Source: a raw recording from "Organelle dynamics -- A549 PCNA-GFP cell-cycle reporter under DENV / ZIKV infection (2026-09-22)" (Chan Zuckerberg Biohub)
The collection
Live A549 human lung adenocarcinoma cells, endogenously tagged with PCNA-GFP (a reporter of DNA replication foci in S phase), were left uninfected (well C2) or infected with Dengue (C3) or Zika virus (C4) at MOI 5, with 70,000 cells seeded per well. Each condition has 28 fields, imaged in 3D on the mantis correlative label-free and light-sheet microscope to follow the cell cycle and cell state during infection.
This movie: one field of the Zika well, not chosen for what it shows, so it may be uneventful. Left panel: PCNA-GFP in white. Right panel: label-free phase of the same field, one plane. 91 frames, 30 min apart, from 3 h to 48 h after infection; virus was added before the first frame. 0.227 µm per pixel. Fluorescence is a projection that may not span the full cell depth, reduced in size, shown with gamma 0.55 and fixed contrast; the brightest parts can saturate. Bleaching, drift and focus are not corrected. No channel reports which cells are infected, and virtual-stain channels are not shown. Fields of one well may overlap, so they are not independent replicates.

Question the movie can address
In a Zika-exposed well, how do PCNA-GFP level and pattern, cell division, cell shape and cell number behave over time, if they change at all?

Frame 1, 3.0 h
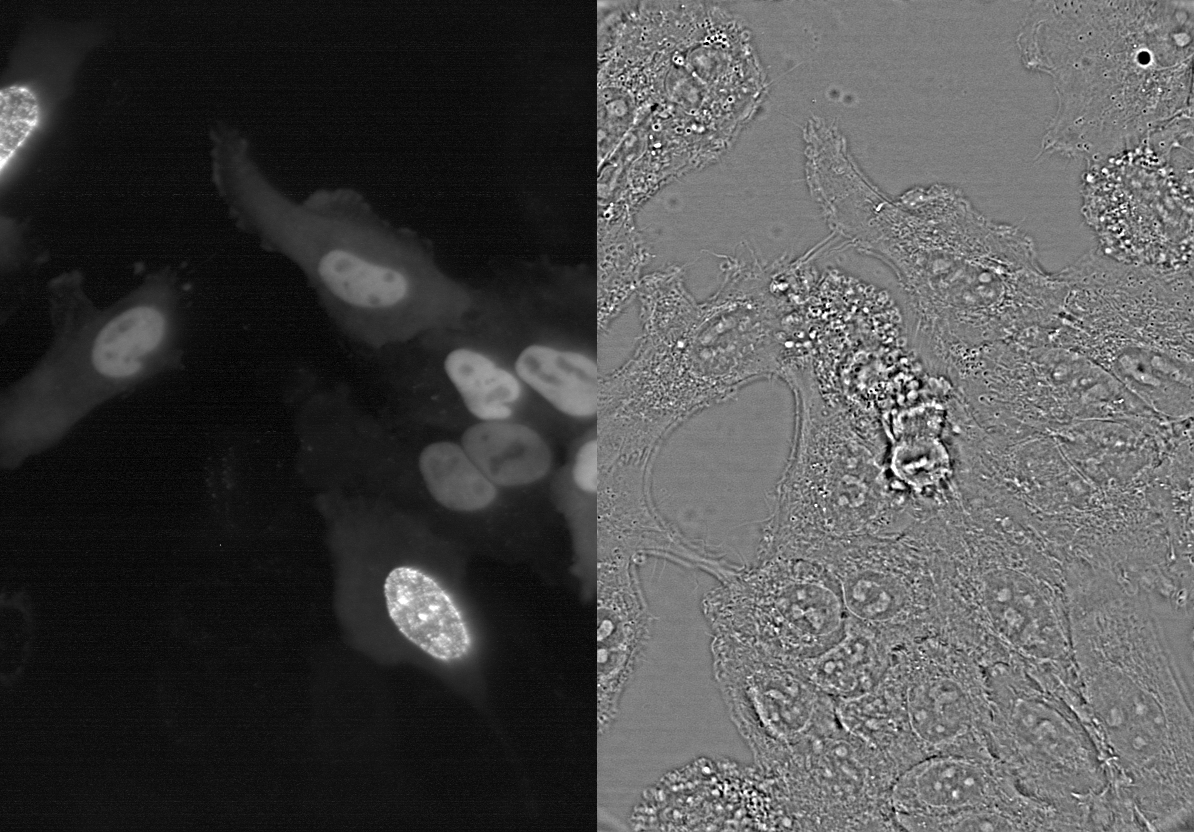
These are A549 lung epithelial cells, a spread, partly joined sheet with open gaps, three hours after Zika virus was added. PCNA is the sliding clamp that holds DNA polymerase on its template. The tagged clamp spreads through the nucleus outside S phase and gathers into foci where DNA is being copied, so its pattern reads out the cell cycle.

Two nuclei are replicating now, one at the field's edge and one in the lower middle. The latter combines fine puncta with larger clumps and a bright rim, which suggests mid-S or later. The other tagged nuclei are smooth apart from dark nucleoli, so they are in G1 or G2, which this pattern alone cannot separate. Many nuclei visible in phase, especially the lower group, carry almost no PCNA-GFP; they are probably untagged or low expressers, so the reporter covers only some cells.

Zika replicates its RNA on ER membranes in the cytoplasm, and other work links it to vacuoles, cell-cycle disturbance and death. At three hours, entry and first translation are likely under way but invisible here. A granular, refractile cluster mid-field, without obvious GFP, includes two compact bodies side by side. They may be cells still spreading after seeding or just after division; dying cells would look similar, and one frame cannot decide. Most neighbours remain flat and intact.

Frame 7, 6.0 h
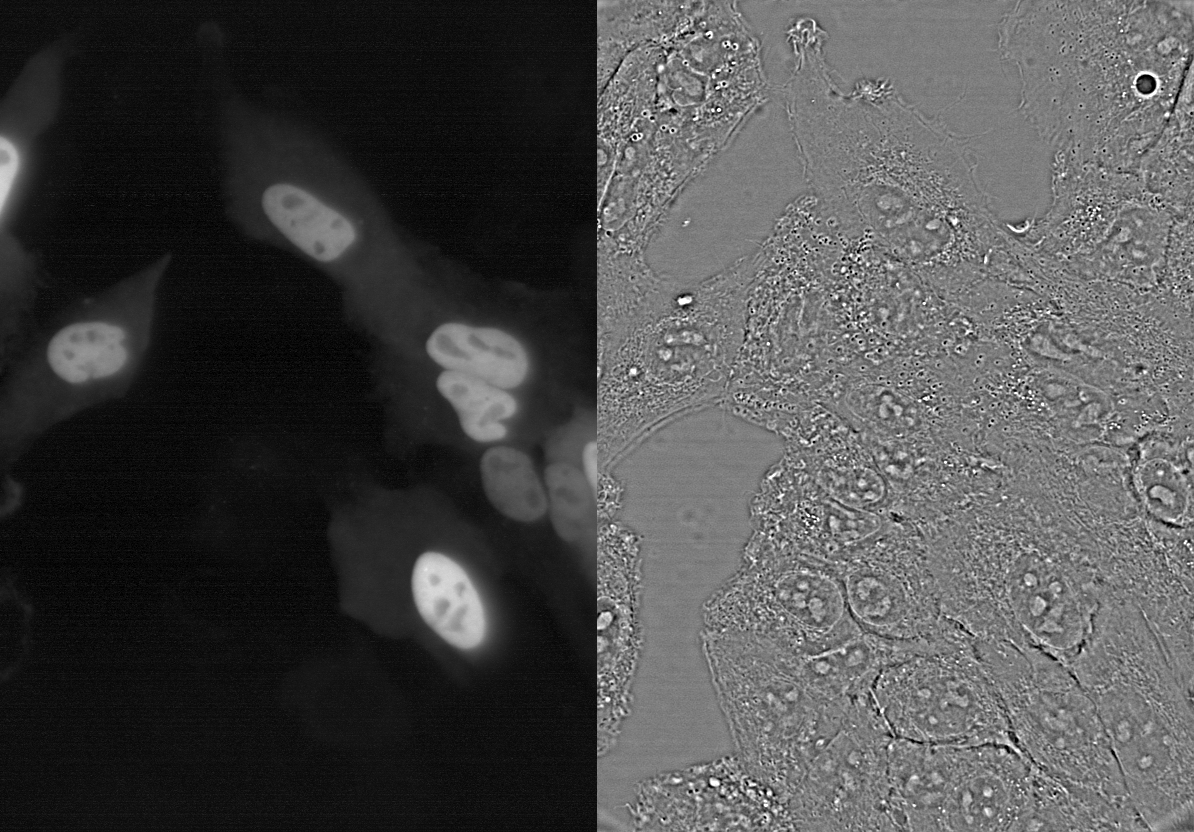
The replicating cell in the lower middle finished copying its genome and entered G2. Its fine PCNA foci gave way to coarser clumps by 5 h, only a few large foci remained at 5.5 h, and by 6 h the clamp was smooth around sharp dark nucleoli, so defocus is not the explanation. This is the normal late-S sequence: as the last, typically heterochromatic, regions are copied, clamps are unloaded and rejoin the nucleoplasmic pool, which stays bright. The edge nucleus also lost its foci, though it is partly out of view. Both cells thus completed S phase after virus exposure, whether or not they are infected.

The granular mid-field cells spread into flat neighbours with visible nuclei, as did a granular cell near the right edge, so these cells were probably respreading after seeding or division. Just below the cluster an untagged cell probably divided: it was flat at 3.5 h, contracted sharply at 4 h, was two small bodies separated by a straight boundary at 4.5 h, and had become two adjacent flat cells by 5-5.5 h. The upper tagged cell migrates, pushing out a ruffled lamella.

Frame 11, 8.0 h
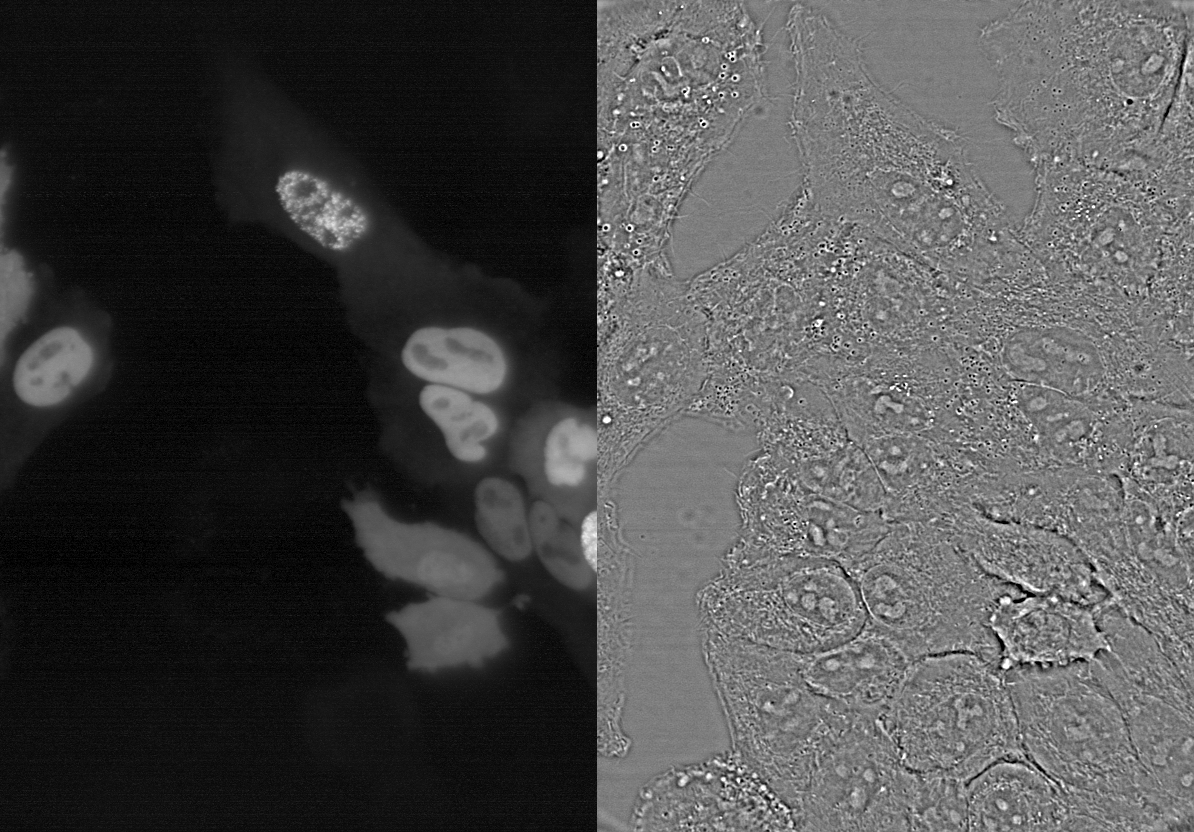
The lower-middle cell went from G2 through mitosis, so it completed S phase and division in the Zika-exposed well. At 7 h its nucleus was intact. By 7.5 h it had rounded, PCNA-GFP filled the whole cell, and a dark bar marked the metaphase chromosomes, which exclude the clamp. The nuclear envelope had broken down and released the nuclear pool, so the dimming is dilution rather than loss of protein. By 8 h two daughters lie side by side and are respreading; one shows a faintly brighter nucleus, probably re-importing PCNA. G2 lasted roughly 1-2 h. A bright edge cell probably divided too: two adjacent tagged cells appear there by 7 h, though partly out of view.

The upper tagged cell entered S phase. Its smooth nucleus became speckled at 7.5 h and filled with foci by 8 h as clamps loaded at replication sites, so it had been in G1. The paired nuclei below it remain smooth. Nothing here shows a virus-induced cell-cycle block, but infection status is unknown.

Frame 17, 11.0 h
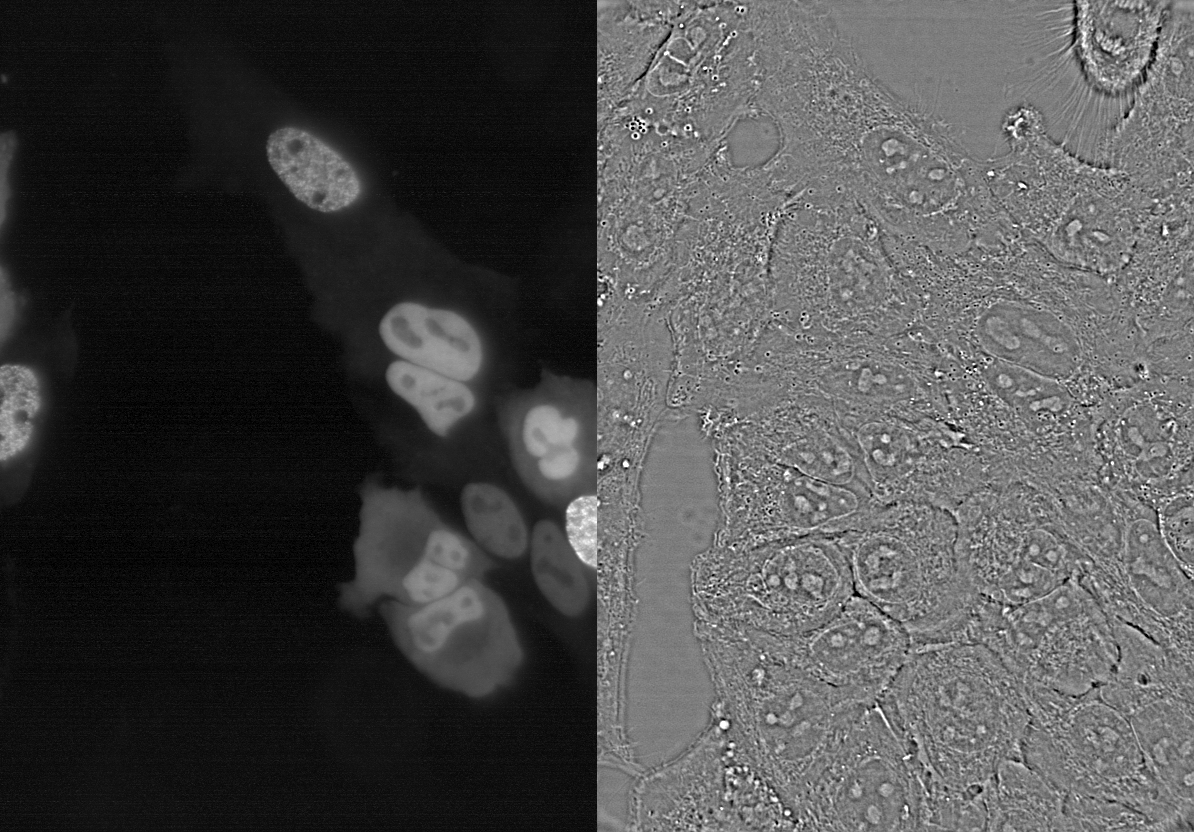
A second tagged cell, at the left edge, crossed from G1 into S phase: its PCNA was smooth through 8.5 h, then gathered into bright clumped foci by 9 h. Those foci became finer and more even by 11 h. The upper cell made the same change over about the same time, its nucleus slightly enlarging, so both follow one early-S course. Probably the first clustered origins to fire load many clamps, then replication spreads across the euchromatin.

The two daughters rebuilt nuclei by 8.5 h and kept concentrating PCNA there, with nucleoli reappearing, which confirms re-import. Their cytoplasm is still brighter than that of other cells, so recovery is gradual. The upper daughter's nucleus looks bilobed or split, origin unclear. The paired smooth nuclei did not change.

Neighbouring cells spread and narrowed the gaps. At the upper right an untagged cell has rounded up with retraction fibres by 11 h, probably entering mitosis, though detachment remains possible.

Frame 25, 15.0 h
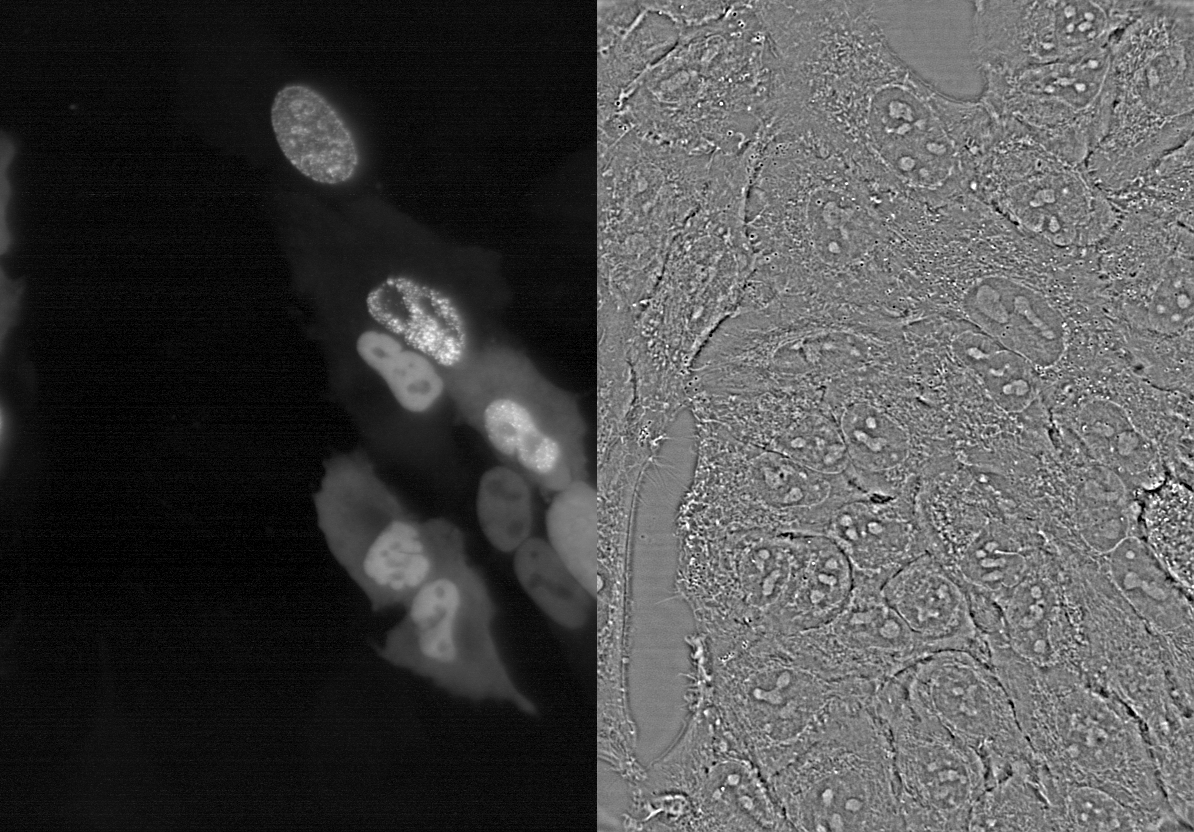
Division and replication both continue. In the lower untagged group several large cells rounded almost together at 12 h: one was a ball on retraction fibres, and beside it lay another large round cell and a freshly separated pair. By 13-13.5 h smaller flat cells with new nuclei filled those places.

More tagged cells are moving from G1 into S phase. The larger of the paired nuclei was smooth through 14 h and packed with bright clumped foci by 14.5 h, repeating the early-S pattern seen before. Its partner stayed smooth, so the two are probably separate overlapping cells, since nuclei sharing cytoplasm usually start replication together. The lobed nucleus to their right became speckled only at 15 h, probably also starting S.

The right-edge cell passed from late S toward mitosis. Its coarse foci persisted to 13.5 h and were largely gone by 14-14.5 h. By 15 h PCNA-GFP was diffuse and phase showed a rounded, granular cell, suggesting envelope breakdown after a short G2. The upper nucleus, about seven hours into S, now has fine foci with a brighter rim and internal patches, consistent with mid-S.

The earlier rounded untagged cell has been replaced by flat cells with two neighbouring nuclei, supporting division over detachment. No cell-cycle block or widespread damage is visible.

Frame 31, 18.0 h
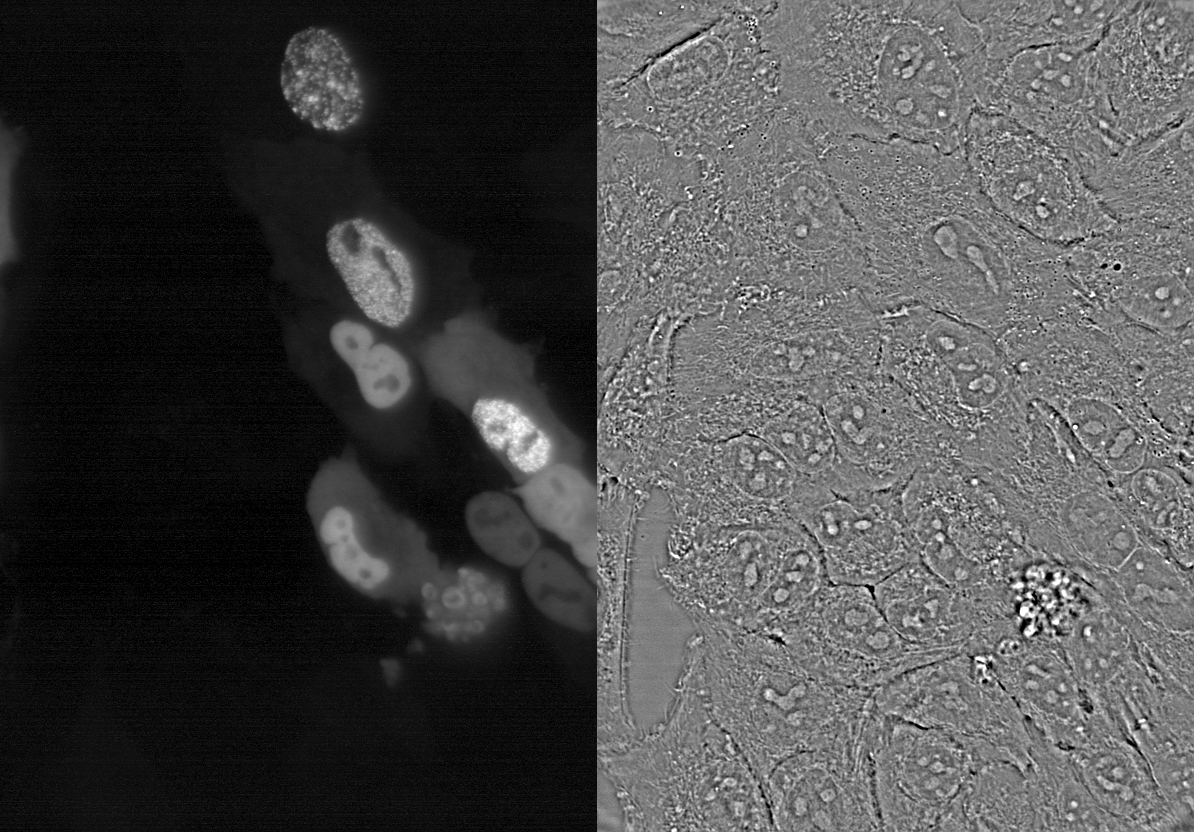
The lower of the two daughters born near 8 h died about nine hours after division. At 17 h it was spread, with an intact, lobed nucleus and smooth PCNA. By 17.5 h it had collapsed into a refractile cluster of blebs, and at 18 h PCNA-GFP marks rounded fragments and rings where the nucleus had been. Such rapid fragmentation suggests apoptosis. Zika could be the trigger, but so could a faulty mitosis. The lobed nuclei of both daughters are weak evidence for a fault, because daughters in an uninfected field of the same experiment also form lobed nuclei in PCNA-bright cytoplasm and survive. Import had also recovered: in this daughter PCNA was about three times as concentrated in the nucleus as in the cytoplasm at 17 h. The sister survives without foci.

Replication continues elsewhere. The upper nucleus moved from fine foci to sparser, coarse ones by 18 h, consistent with late S about ten hours after entry. The larger paired nucleus went from clumps to fine foci, and the right-hand lobed nucleus confirmed its S entry with strong foci from 15.5 h. The right-edge cell has respread with a reforming nucleus, supporting mitosis. Untagged cells also rounded and respread, including an adjacent pair at 16 h, so division goes on alongside this one death.

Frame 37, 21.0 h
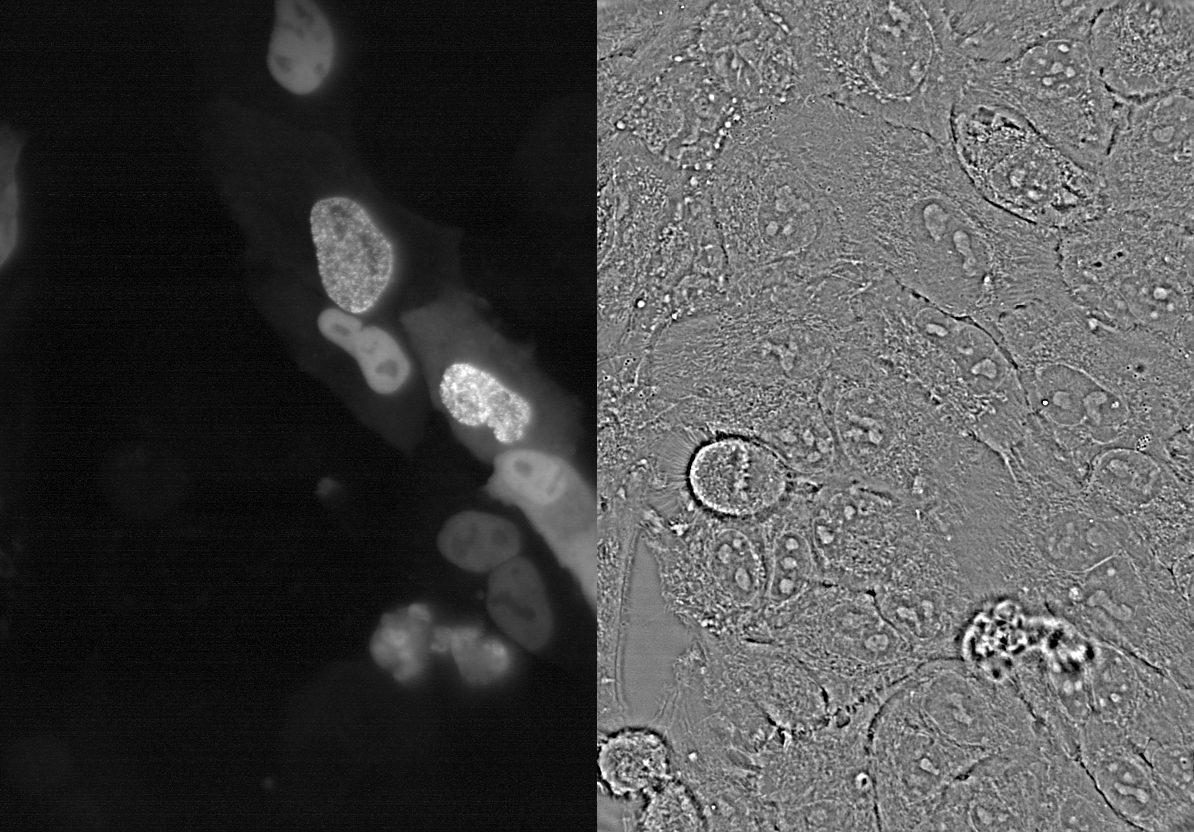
The second daughter of the 7.5-8 h mitosis has now died too, about an hour after its sister. It was spread with an intact nucleus at 18 h, blebbing around a condensed nucleus by 18.5 h, and fragmented by 19 h. Such synchrony between sisters may reflect a shared inherited cause, such as mitotic damage or infection passed on from the mother, but the two cells are also neighbours, so a local signal or chance would fit. Lobed nuclei alone do not decide, since uninfected daughters can have them and live. The two corpses stay close together and lose fine structure without visible clearance by neighbours.

The upper tagged cell completed replication: its coarse foci thinned to a few by 19.5 h and PCNA was smooth by 20 h, so S phase took roughly 12 h and it is now in G2. The larger paired nucleus keeps fine foci with a stronger rim, suggesting mid-S, while its lobed partner remains smooth.

Untagged cells still divide. One at the upper left rounded at 18.5 h, split by 19 h and then respread; another holds a metaphase plate at 21 h. A cell at the upper right has become compact and coarsely granular, possibly from stress or vacuolation.

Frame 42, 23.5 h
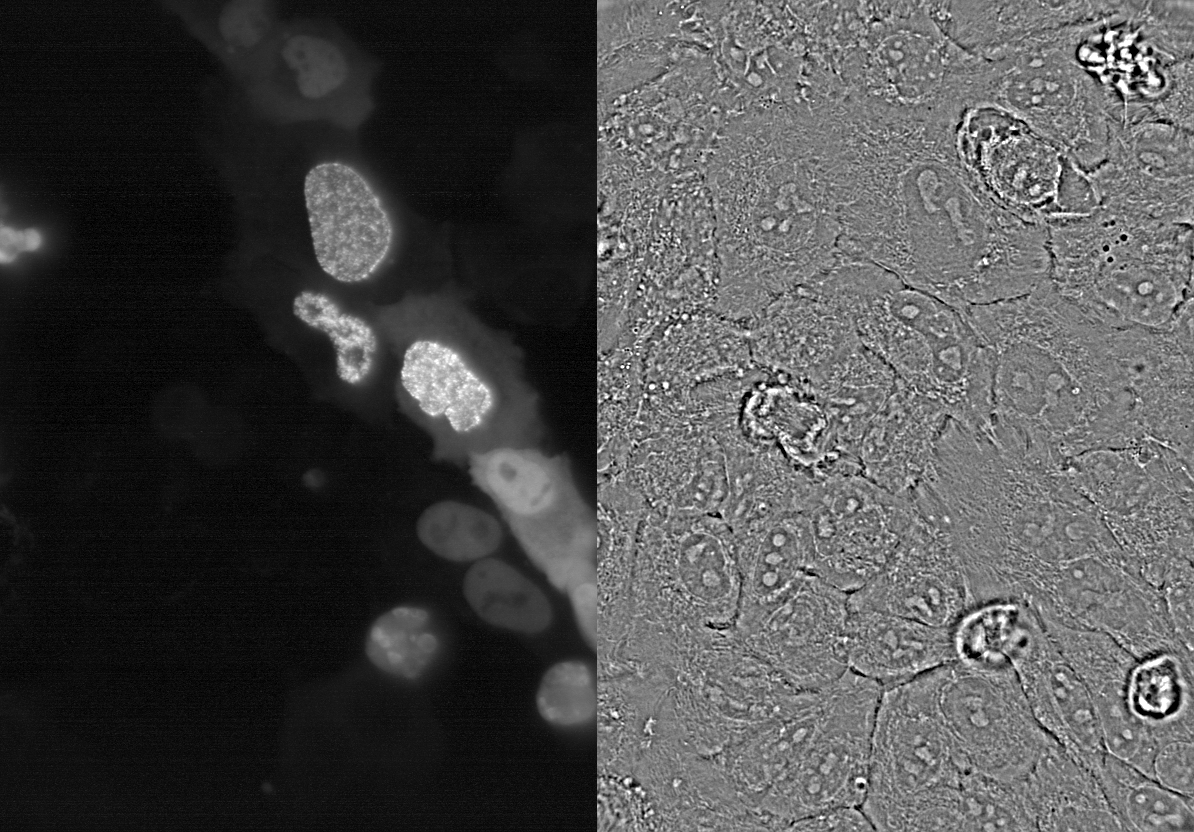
The upper tagged cell divided after about 1.5 h in G2. Its nuclear PCNA was released through the cell by 21.5 h, marking envelope breakdown; two rounded daughters lay together at 22 h, and by 23 h they had respread and were concentrating the clamp in new nuclei. This cell entered S near 8 h, so it ran the whole sequence from S phase to division after virus exposure.

The smooth lobed partner of the paired nuclei loaded clumped early-S foci between 22 and 22.5 h, about eight hours after its neighbour, in both lobes at once. This supports separate cells, the smaller one with a single misshapen nucleus. The larger nucleus keeps fine foci, still mid-S.

Untagged cells divide too, one splitting at 22 h and another leaving metaphase after 23 h. Death also continues: an untagged blebbing cluster appeared at the upper right by 22.5 h, and the left-edge tagged cell became bright, rounded lumps at 23.5 h, probably apoptotic. The granular upper-right cell now has clear pockets at its ends, possibly vacuoles. Without an infection marker, virus remains only one possible cause.

